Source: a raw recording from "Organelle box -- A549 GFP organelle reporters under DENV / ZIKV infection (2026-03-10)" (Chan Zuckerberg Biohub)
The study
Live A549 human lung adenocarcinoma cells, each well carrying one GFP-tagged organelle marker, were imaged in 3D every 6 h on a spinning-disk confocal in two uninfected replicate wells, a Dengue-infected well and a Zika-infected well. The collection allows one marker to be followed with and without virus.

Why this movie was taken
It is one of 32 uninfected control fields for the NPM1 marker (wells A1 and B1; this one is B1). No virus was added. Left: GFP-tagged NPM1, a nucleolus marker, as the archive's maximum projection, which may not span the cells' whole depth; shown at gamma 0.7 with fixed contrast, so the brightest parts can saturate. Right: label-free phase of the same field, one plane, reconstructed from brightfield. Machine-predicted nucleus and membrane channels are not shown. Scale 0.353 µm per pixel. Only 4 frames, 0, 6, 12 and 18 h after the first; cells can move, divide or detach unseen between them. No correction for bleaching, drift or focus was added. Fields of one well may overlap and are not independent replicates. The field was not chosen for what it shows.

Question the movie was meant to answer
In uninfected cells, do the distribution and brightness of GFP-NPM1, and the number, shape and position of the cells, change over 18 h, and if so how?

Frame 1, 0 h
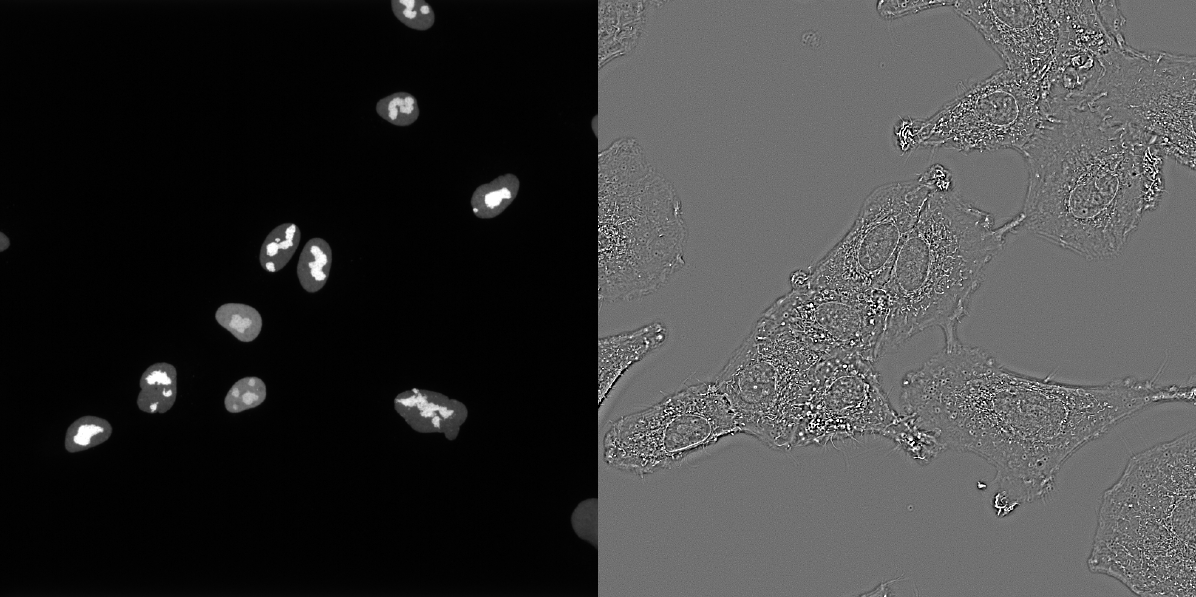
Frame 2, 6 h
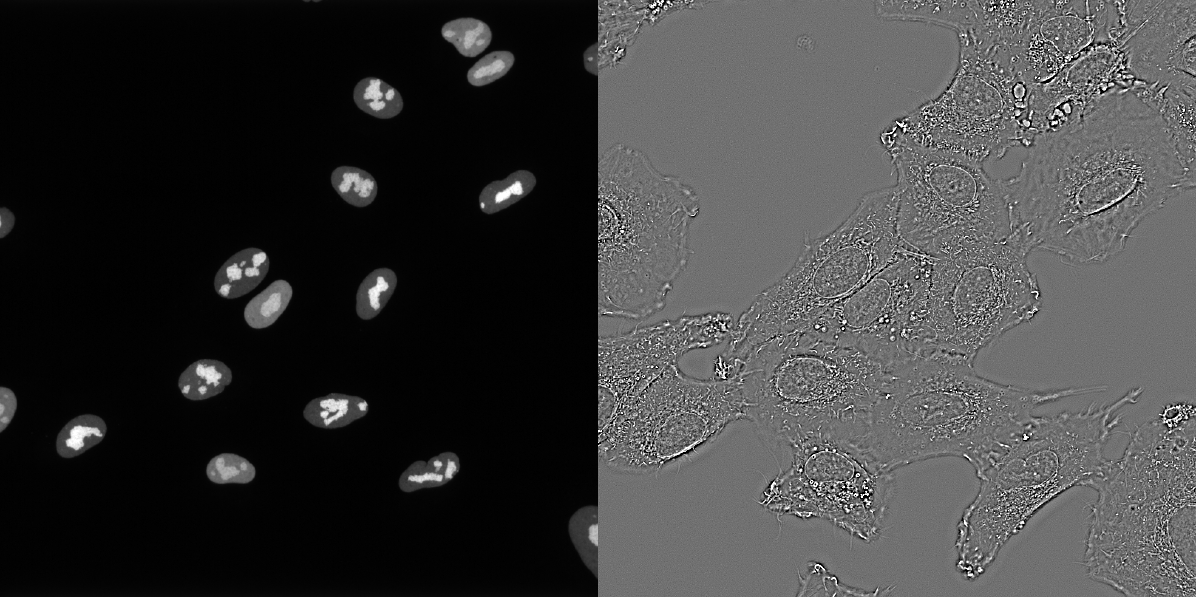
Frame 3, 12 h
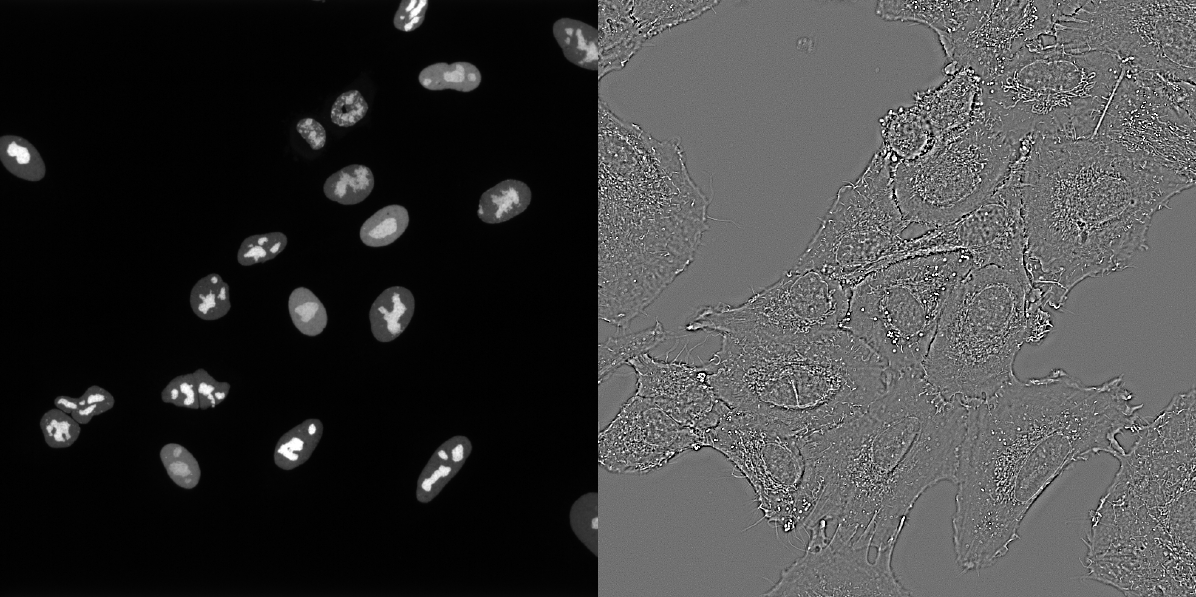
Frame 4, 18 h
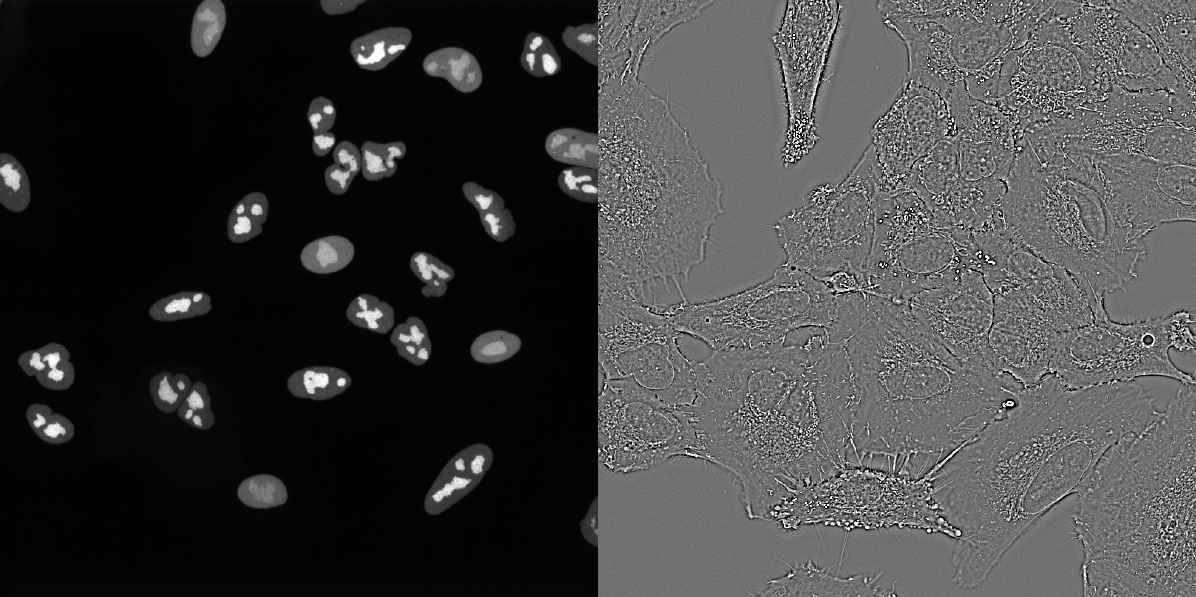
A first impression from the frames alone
A seamed nucleus becomes two lobed nuclei in one cell, followed by NPM1 haze in the cytoplasm. Seen: the likely precursor at 6 h has no seam. At 12 h a straight dark seam divides the NPM1 signal, each half has nucleoli, and phase shows a line inside the nuclear outline. At 18 h two lobed nuclei lie side by side, a faint haze surrounds both with no visible border between them, and nucleoplasmic NPM1 is about 40% lower. Known: envelope rupture can spill nuclear proteins into the cytoplasm. Inference: a binucleate cell after failed cytokinesis, later leaking from one or both nuclei, fits best. The nucleoli remaining bright while the nucleoplasmic pool falls would fit preferential loss of the mobile pool.

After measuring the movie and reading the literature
Two-nucleus cell leaks a nuclear protein
In one uninfected lung cancer cell, two nuclei pressed together behind a straight seam at 12 h share one cytoplasm that by 18 h glows faintly with the nuclear protein NPM1, which a break in a nuclear envelope could explain but was not directly tested.

The tests that would prove this, a rupture reporter, a lamin or DNA marker, a z-stack, a membrane channel and frames between 6 and 18 h, are not available. What follows rests on one cell and one hazy frame.

GFP-NPM1 normally stays in the nucleus, mostly in nucleoli. The likely precursor at 6 h has one smooth nucleus. At 12 h a straight line, seen in GFP and phase alike, divides the nuclear signal into nearly equal halves, each with nucleoli. At 18 h two lobed nuclei lie side by side.

At 18 h a faint signal fills the spread cell, with a sharp edge and the highest level of 23 objects measured (1.81; most others 0.07-0.83, three in a crowded corner 0.95-1.66). It is equal on both sides and shows no step below the seam; the upper end could not be tested. The leaked protein acts as a cytoplasmic fill and argues for one binucleate cell.

The nucleoplasm fell 38%, beyond six of six matched neighbours (-13 to +2%), confirming the reader's figure. Several measurements cut against a strong reading. The nuclei spread, which could explain about half of the fall. Total nuclear signal fell 10%, within neighbours' scatter. Nucleoli dimmed 29%, as did those of one neighbour without haze. The left nucleus is dimmer than the right, but close pairs without haze differ as much, so I do not claim that only one nucleus leaked.

The maximum projection may miss depth and undercounts cytoplasm, and can distort concentrations and totals. It could hide a fold or overlap, but it cannot make a haze with a cell-shaped edge in one cell and not its neighbours. Saturation is minor here (2% of nucleolar pixels at 12 h, none at 18 h).

The best explanation is binucleation, most simply failed cytokinesis, then envelope rupture. Regulated export or nucleolar stress remains a real rival; recent mitosis is less likely. No link between binucleation and leak is shown: the sequence recurs in 0 of 5 other movies, most close pairs have no haze, and haze also surrounds spread single-nucleus cells in 2 of 5 movies.

The record has no paper. The nearest result opened, PMC4962089, reports spontaneous ruptures in cultured cells; PMC6256246 reviews cytokinesis failure and rupture together. Only the ordered sequence in one cell, with NPM1 as marker, is left as new, and ten searches of an open subset cannot show that it is unreported.

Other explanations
1. Regulated export of NPM1, weaker import, or nucleolar stress without rupture: about 22%. Dimmer nucleoli and nucleoplasm fit it equally; no reporter separates it from rupture.
2. Mitosis just before 18 h: about 6%. Division-like pairs have haze but are small, separate cells with fragmented nucleoli; here two nuclei were seamed at 12 h without haze.
3. Two adjacent cells: about 6%. Flat haze across the lower seam argues against it; the upper end is untested.
4. Folded or splitting single nucleus: about 8%. A notch is present at 0 h, but the 6 h outline is smooth and two bodies are apart at 18 h; no z-stack.
5. Cell fusion as the source of the second nucleus: about 8%; not excluded by 6 h gaps.
6. Glow, bleaching, focus, display: under 2%.
These concern different steps and do not sum to one.

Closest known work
NEAREST: PMC4962089 (passages opened): spontaneous nuclear ruptures in cultured cells; 5-10% of wild-type HT cells in 3 h; recovery half-time minutes to about an hour. Same: nuclear protein spills without killing the cell. Differs: NLS reporter, no nucleolar marker or binucleate case in the passages read.
PMC6256246 (passages opened): review linking lamin A/C loss to both cytokinesis failure/tetraploidy and interphase rupture; the nearest concept for the combination, but no such sequence in one cell in the passages read.
PMC7529418 (passages opened): review citing ruptures in about 8% of osteosarcoma cells; no match for binucleate or nucleol.
PMC8928808 (passages opened): lamin-B dilution at high curvature in A549; same line, no NPM1 or binucleate match.
PMC12669966 (passages opened): bleb rupture; no A549 or binucleate match.
PMC13618999 and PMC8750110 (opened by word search): no match for the terms.
PMC4910772, PMC5355243 (not opened): induced binucleation filmed live.
What is left as new: only the order of events in one unperturbed cell with NPM1 as the marker.

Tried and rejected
One-nucleus leak as a main claim: withdrawn, because asymmetry of 0.17 is not exceptional. Net loss of nuclear NPM1: not shown, -10% against -13 to +21% in neighbours. Nucleoli stay bright: only partly, -29%. Glow, bleaching, focus: rejected. Residual mitotic haze: disfavoured. Direction of haze as a pointer to the hole: confounded by thickness. Recovery in DENV_7 between 0 and 6 h: not counted, the 6 h frame is globally dim. Close-pair detector: includes single lobed and unrelated nuclei, so not a binucleation rate.

